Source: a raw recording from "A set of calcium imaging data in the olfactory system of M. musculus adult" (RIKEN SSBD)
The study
In vivo two-photon GCaMP imaging of the adult mouse olfactory system, from sensory neurons and their axon terminals in glomeruli to mitral/tufted (M/T) cells. The collection compares activity during nasal airflow (natural breathing, artificial sniffing or continuous flow) and during odors at several dilutions.

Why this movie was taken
It is one trial of a series with guaiacol or acetophenone under continuous or periodic airflow. Here, guaiacol 1:1000 with continuous airflow instead of sniff pulses (inferred from file labels; the odor itself may be pulsed). The signal is thought to come from M/T dendrites in glomeruli (inferred); GCaMP variant not recorded. Both panels show the same 509 x 24 µm strip, 0.66 µm per displayed pixel (enlarged 3x). Top: fluorescence, gray, lightly smoothed. Bottom: dF/F against the 47-52 s mean, 4 µm blur: black no change, red +30%, yellow +80%, white +150% or more, blue -25%, cyan -50%. 207 frames, 0.106 s apart, each the mean of 3 scans, covering 47.0-68.8 s of a 76 s recording. Odor onset is not recorded; about 54 s is inferred from other sampled trials. No motion or bleaching correction, so movement or drift can mimic signal.

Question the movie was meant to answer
Does fluorescence along the strip change around the odor period under continuous airflow, and if so where, when and in which direction?

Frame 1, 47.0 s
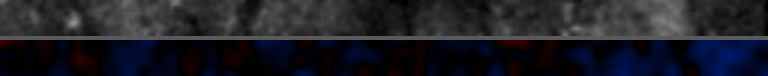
Mitral and tufted cells, the output neurons of the olfactory bulb, probably supply this signal through dendritic tufts in the glomeruli. Each glomerulus gathers sensory axons that carry the same odorant receptor, so an odor becomes a pattern of excited, unaffected and inhibited glomeruli. Glutamate from these axons depolarizes the tufts and lets calcium in, which GCaMP reports as brighter fluorescence. Periglomerular and short-axon cells can inhibit them, and fluorescence can then fall below rest if the cells had been firing tonically. Sniffing normally delivers odor in pulses, and airflow alone can drive sensory neurons mechanically. Continuous flow removes that rhythm, so this trial tests what guaiacol does without it.

The tissue now appears to be at its pre-odor baseline, about 7 s before the inferred onset. Resting fluorescence forms broad patches split by darker gaps, probably glomerular neuropil with intervening cells or vessels, and the small bright spots may be somata or thick dendrites. No patch shows a strong calcium rise. Most of the strip lies near its own mean with weak scattered deviations, while one end, including dim tissue beyond the brightest patch, sits modestly lower. That could reflect ongoing activity, but noise in dim tissue or slight movement would look similar.

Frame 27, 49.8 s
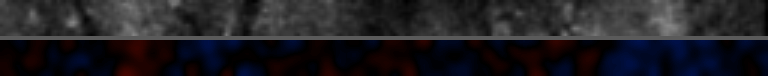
The mitral and tufted cell tufts are still at pre-odor baseline, with small calcium fluctuations that rise and fall but do not build. The clearest is in the broad patch next to the isolated bright spot: its GCaMP signal sits slightly below its mean at 47.0 s, rises modestly by 47.4-48.0 s (well under about 30%) and has largely subsided by 48.4 s. The brightest patch, toward the other end, also rises weakly, falls, recovers and is low again now.

At 47.4 s several patches brighten together, and the brightest one does so up to its border while the dim tissue beyond stays low. Tufts sharing a glomerulus receive common input, so spontaneous or airflow-driven firing could produce this, but slight focus shifts from pulsation or breathing could too. That dim tissue later crosses slightly above its mean, so its earlier low reading was not sustained inhibition. A convincing guaiacol response must outlast or exceed this flicker.

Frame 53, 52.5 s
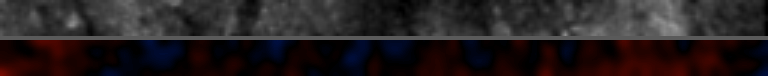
The mitral and tufted cell tufts still show no guaiacol response; their GCaMP signal keeps wavering around rest. The brightest patch rises weakly from below its mean by 50.7 s, dips at 51.1 s, and is modestly raised again now. At 51.1 s most patches dip together, and by 51.6 s the dip is mainly in the half of the strip containing the isolated bright spot. By 52.1 s it has largely faded, too brief and diffuse to call odor-evoked inhibition.

The present rise, under about 30%, involves both ends of the strip. It runs from the brightest patch across its border into the dim tissue beyond, where fluorescence was already raised at 52.1 s. Input to one glomerulus should largely respect its border, so a slight focus shift or shared airflow-driven activity is probably a better explanation. An early odor response cannot be excluded because onset is only inferred, but it would have to persist or grow.

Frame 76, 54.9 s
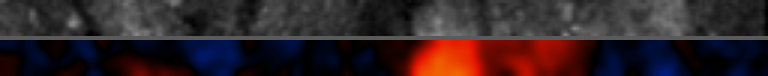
Mitral and tufted cell tufts in one probable glomerulus have switched on abruptly, the first change to stand clear of the flicker. A previously dim patch about 45 µm wide, beside the dark central gap, is still at rest at 54.8 s. By 54.9 s, one frame later, its GCaMP signal is about 40% above baseline, nearly 50% at its strongest. The rise stops sharply at the gap and landmarks elsewhere hold position, so local calcium entry explains it better than a focus shift. Guaiacol-driven glutamate release from its sensory axons is the likely cause, given the inferred onset near 54 s.

Tissue on its other side rises less, about 15-20%, up to the edge of the brightest patch. It may be a second glomerulus with weaker input, though scattered light could add some signal. The brightest patch is slightly low, but it dipped similarly at 54.1 s, so inhibition is not shown. Weak rises like those at 52.5 s kept coming and going at both ends without building, so they were not an early odor response.

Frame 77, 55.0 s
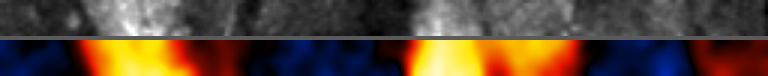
Guaiacol has probably now recruited mitral and tufted cell tufts in a second region, the broad patch next to the isolated bright spot. Near rest at 54.9 s, its GCaMP signal is roughly 80-100% above baseline one frame later, across about 55 µm at half height. The first responding patch has meanwhile climbed from about 40% to about 110%. The lag of about 0.1 s could reflect weaker or later sensory input, though each frame averages three scans, so the true difference is uncertain.

The tissue beside the first patch now reaches about 55-70%, with a weaker seam between them. Scattered light should fade with distance rather than recover past a seam, so this supports a separate glomerulus with its own input.

The long stretch between the responding regions and the brightest resting patch both stay near or slightly below rest. That selectivity fits receptor-specific input better than movement; the small dips remain within earlier flicker, so inhibition is still unproven.

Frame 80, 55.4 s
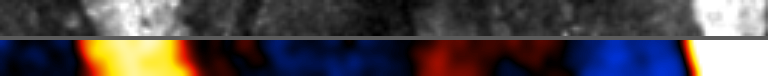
Guaiacol has probably now recruited tufts in a third place, the dim tissue beyond the brightest resting patch, while the earliest responders have already fallen back. This late tissue is barely raised at 55.0 s, passes about 100% at 55.1 s and exceeds 150% from 55.3 s. Cell-body-sized spots that stay darker within it may be unlabelled somata among the active dendrites. Its sharp border suggests a separate glomerulus, perhaps with later or slower input.

The first responder falls from about 110% to about 15%, and its neighbour returns close to rest. Such brief calcium entry suggests a short volley of firing, ended by fading input or feedback inhibition. The patch next to the isolated bright spot peaks at 55.1-55.3 s and is only starting to decline. A narrow region beside it rises about 25% at 55.1 s and is already back near rest, a brief response or light from its stronger neighbour.

The brightest resting patch sinks steadily to roughly 15-20% below baseline, deeper than its earlier flicker. Periglomerular or short-axon cells may be suppressing its tonic firing, although persistence still needs testing.

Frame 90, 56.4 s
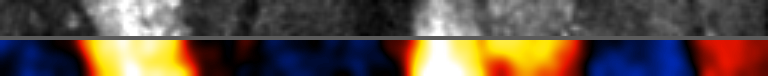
The mitral and tufted cells in several probable glomeruli are firing in repeated bursts. The first responder is at rest at 55.5-55.6 s, exceeds about 100% at 55.7-55.9 s, drops to about 25% at 56.1 s, then reaches about 140% at 56.3-56.4 s. Its neighbour and the patch next to the isolated bright spot rise and fall with it, the three bursts so far being about 0.6 s apart on average. The patch by the spot peaks up to 0.1 s later and never returns to rest, so its calcium clears less between bursts.

This synchrony across separate probable glomeruli suggests a shared rhythmic drive despite the continuous airflow. No such rhythm was present before the odor, which argues against residual breathing. Artificial sniffs given every 0.6 s to this same strip pace the same cells at this interval, so odor arriving in pulses is the likeliest driver; a bulb-generated rhythm is not excluded.

The late responder behaves differently: it stays above 150% until about 55.7 s, then decays to about 25% without a second large burst, perhaps because its input adapted or inhibition holds it down.

The brightest resting patch partly recovers but stays about 5-12% below baseline, which makes sustained suppression more plausible.

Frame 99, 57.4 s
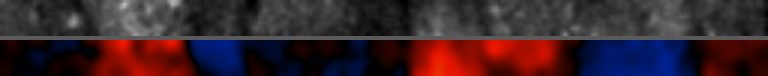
The mitral and tufted cells keep bursting: the synchronous responders fall together at 56.7 s, surge again at 56.9-57.1 s and are in the next trough now. The first responder swings from about 20% to above 140% and back to about 25%, so its drive has not adapted appreciably. Successive peaks stay a little over 0.6 s apart.

The patch by the isolated bright spot is already weakening. Its peaks fall from nearly 130% at 55.8 s to about 115% and now 97%, and its troughs sink from about 50% to 30% and then below 20%. The same pulses therefore excite it less each time, through adapting sensory input or growing inhibition. A narrow region beside it dips about 5-8% in both troughs, when fine structure at the neighbouring dark gap also changes; rhythmic inhibition, changing light from the patch or slight tissue movement could cause that.

The late responder sinks to 5-10% but still shows small rises at 56.6 and 57.3 s. Each comes about 0.3 s after the first responder's peak, close to the delay of its first surge. It may still be following the pulses weakly and late, although half a cycle of delay would also look like antiphase firing.

The brightest resting patch stays about 10% low through bursts and troughs, strengthening the case for sustained suppression, though slow drift is not excluded.

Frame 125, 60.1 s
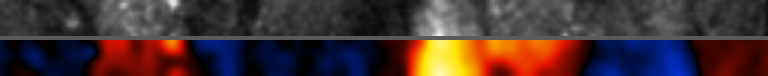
The mitral and tufted cells have fired five more bursts, peaking near 57.6, 58.1, 58.7, 59.4 and 59.9 s, and the patch next to the isolated bright spot is losing its response while the first responder is not. The first responder reaches about 140% every time and falls to 23-29% between; its neighbour swings between about 10% and 70%. In the patch by the spot, successive peaks shrink from about 80% to 70, 50, 36 and 26%. Its troughs sink from about 16% to slightly below rest by 59.2 s and nearly 10% below by 59.8 s. The frame now catches the falling side of the latest burst.

The shared rhythm therefore survives with undiminished drive to one probable glomerulus while another's gain falls step by step. That makes general clearing of guaiacol a poor explanation, unless the first responder's input is saturated. Receptor adaptation in the fading glomerulus, or inhibition that accumulates there, fits better; the movie cannot choose between them.

The late responder makes small rises to about 15% at 57.9, 59.1 and 59.7 s, again about 0.3 s after the first responder's peaks. Repetition at one fixed delay makes a weak, late response to each pulse more likely than noise. The brightest resting patch stays low, mostly 4-12%, consistent with sustained suppression.

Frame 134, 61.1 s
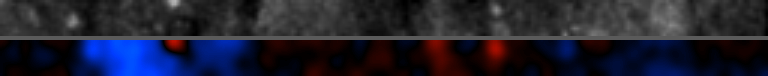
The mitral and tufted cells by the isolated bright spot have switched from excitation to probable inhibition, while the other synchronous responders have just fired what is now the tenth burst. The patch's GCaMP signal falls to about 12% below rest at 60.3 s, regains only about 15% above rest at 60.7 s, its weakest burst yet, then sinks to 20-25% below by 61.1 s. A bright spot at its edge stays raised, as a soma or thick dendrite that clears calcium slowly might, and landmarks hold to within about a micron, arguing against a general loss of light or sideways movement. The deepening troughs suggest that periglomerular or short-axon inhibition, or adapting sensory input, now outweighs excitation and silences tonic firing.

The first responder dips to about 25%, reaches 140% at 60.5 s, then drops to about 5%, well below its usual trough. Its neighbour peaks near 70% and returns to rest. Drive was still full at the last peak, and the fall this time goes further than between earlier bursts.

The brightest resting patch is nearing rest, so its suppression may be lifting. The late responder again makes small rises at 60.2 and 60.9 s, about 0.3 s after each burst, and is now at rest.

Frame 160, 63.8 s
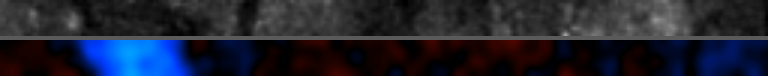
The mitral and tufted cells have probably lost their guaiacol drive, leaving deep suppression in the patch next to the isolated bright spot. Its GCaMP signal falls from 20-25% below rest to about 30% below by 62 s, roughly 35% at its centre, then holds there without rhythmic recovery. Adjoining tissue and the isolated bright spot stay near rest, so bleaching or general dimming is unlikely. Such a drop implies substantial resting calcium, probably from tonic firing. In awake mice, glomeruli carry basal activity driven partly by airflow (PMC13116878), and losing it would look like this. Periglomerular or short-axon inhibition, the cells' own afterhyperpolarization or adapted sensory axons could silence it. The bright spot at the patch's edge fades smoothly over about a second after the bursts stop, as slowly clearing calcium would, so it gives little support for a focus shift.

The first responder dips about 6% below rest at 61.5 s, then stays near it; its neighbour's rise of about 10% fades. No burst appears where the next was due, near 61.2 s, consistent with odor ending after ten pulses.

The late responder lies 5-10% low, with no further small rises tied to bursts. The brightest patch returns to rest just as the bursts stop, so its dip was probably odor-linked suppression rather than steady drift.

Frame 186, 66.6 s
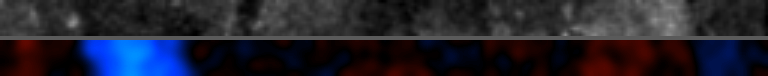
The mitral and tufted cells by the isolated bright spot remain silenced, with almost no recovery about 4 s after their patch bottomed out. Its GCaMP signal holds at about 30% below rest with the same borders and lifts by only 2-3% from about 65.6 s, while the bright spot and tissue beyond stay near rest. Such a plateau needs a lasting cause: ongoing periglomerular or short-axon inhibition, slow afterhyperpolarization, or adapted sensory axons no longer supplying tonic input. The movie cannot choose between them. A chance focus shift is unlikely, because repeat trials of this odor suppress the same patch to the same depth. With artificial sniffs, the patch also stops following the airflow just after the odor, while the first responder continues to follow it.

The first responder and its neighbour stay near rest without bursts, so guaiacol drive has not returned. The narrow region next to the suppressed patch still wavers, dipping up to about 10%, but irregularly and more slowly than the bursts. These dips need no odor drive; they could be tissue movement or ongoing activity, and they do not settle what caused the earlier ones.

The brightest patch rises by no more than about 8% and falls back between, too weakly to show rebound. The late responder wavers between about 5% above and 7% below rest.

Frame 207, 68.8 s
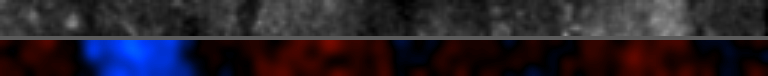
The mitral and tufted cells by the isolated bright spot are still suppressed as the movie ends, about 6 s after their patch bottomed out, but they have begun to recover. The patch's GCaMP signal eases from about 29% to 21% below rest, and from about a third to a quarter below at its centre, while the borders hold. So slow a lift would suit fading inhibition, a slow afterhyperpolarization or gradually returning tonic input. A thin process, possibly a dendrite, becomes clearer within the patch. It lies where the brightest strand was during the bursts, so returning calcium could explain it, although a small focus change could also contribute.

The first responder, its neighbour and the late responder stay near rest without bursts. The long stretch beside the narrow dipping region is raised by only a few percent, within its earlier flicker, so there is no rebound.

Continuous airflow therefore did not prevent a patterned response: ten regular bursts in some probable glomeruli, a single large surge in another, and excitation turning to lasting suppression in one. Odor pulses about 0.6 s apart probably paced the bursts, but no valve record confirms this.

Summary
Sensory axons sharing a receptor excite mitral and tufted cell tufts within a glomerulus, while local interneurons can suppress them. GCaMP reports the resulting calcium, here probably in tufts. Until 54.8 s the tufts only flickered around rest. At 54.9 s the patch beside the central gap switched on, its neighbour more weakly; the patch by the isolated bright spot followed at 55.0 s, and the dim tissue beyond the brightest patch surged at 55.1-55.4 s. The first three then burst together, ten times in all, 0.61 s apart, the last at 60.5 s. The first responder reached about 140% from its second burst to the end. The patch by the bright spot weakened at every burst after 55.8 s, from nearly 130% to 15%; its troughs passed below rest from 59.2 s, and by 62 s it lay about 30% below. The late responder decayed after one surge, with only small later rises. The brightest patch sank 15-20% at 55.4 s, stayed mildly low and returned to rest as the bursts stopped. Suppression by the bright spot had eased to about 21% by 68.8 s.

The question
Fluorescence does change around the inferred odor period, in both directions and in restricted places. It rises in four probable glomeruli from 54.9-55.4 s, beyond 150% at some peaks, while the long stretch between responders stays within a few percent of rest. It falls lastingly in one initially excited patch (61.1 to 68.8 s), and modestly in the brightest patch (55.0 to 61 s). The answer is clear for where, when and in which direction: a repeat with continuous airflow and two trials with artificial sniffs show the same excited and suppressed patches, so chance drift or focus shift is unlikely. Continuous airflow removes the sniff-locked ripple seen before and after odor in the sniff-pulse trials, but not the bursts during odor. Onset, offset and pulse times are unrecorded and no odor-free trial was compared, so guaiacol is the probable rather than proven cause.

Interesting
1. Excitation turned into suppression in one probable glomerulus and outlasted the last burst by at least 8 s; in the repeat trial it had only partly recovered 10 s after the odor period. With artificial sniffs, the same patch follows each sniff before the odor and stops doing so just after it, which suggests that airflow-driven tonic activity was lost. Lateral inhibition, afterhyperpolarization or adapted sensory axons could explain it. I am confident of the decrease, not its cause. Axon-terminal imaging and local GABA-receptor block would separate these.

2. Separate probable glomeruli burst together at about 1.6 Hz despite continuous airflow. The rhythm is absent before and after the odor, and the sniff-pulse trials show the same ten bursts at the same interval, so pulsed odor is the likeliest pacemaker; residual breathing is unlikely and a bulbar rhythm is not excluded. Recording the odor valve, then giving constant odor, would settle this.

3. The late responder first peaked about 0.3 s after the first responder, then made weak rises about 0.3 s after its later bursts. In sniff-pulse trials it keeps a similar phase even without odor, so late timing may belong to this glomerulus rather than to the odor. I am fairly confident of the timing; because 0.3 s is half a cycle, delay and antiphase inhibition cannot be told apart. Varying the pulse interval, with imaging of sensory terminals, could separate them.

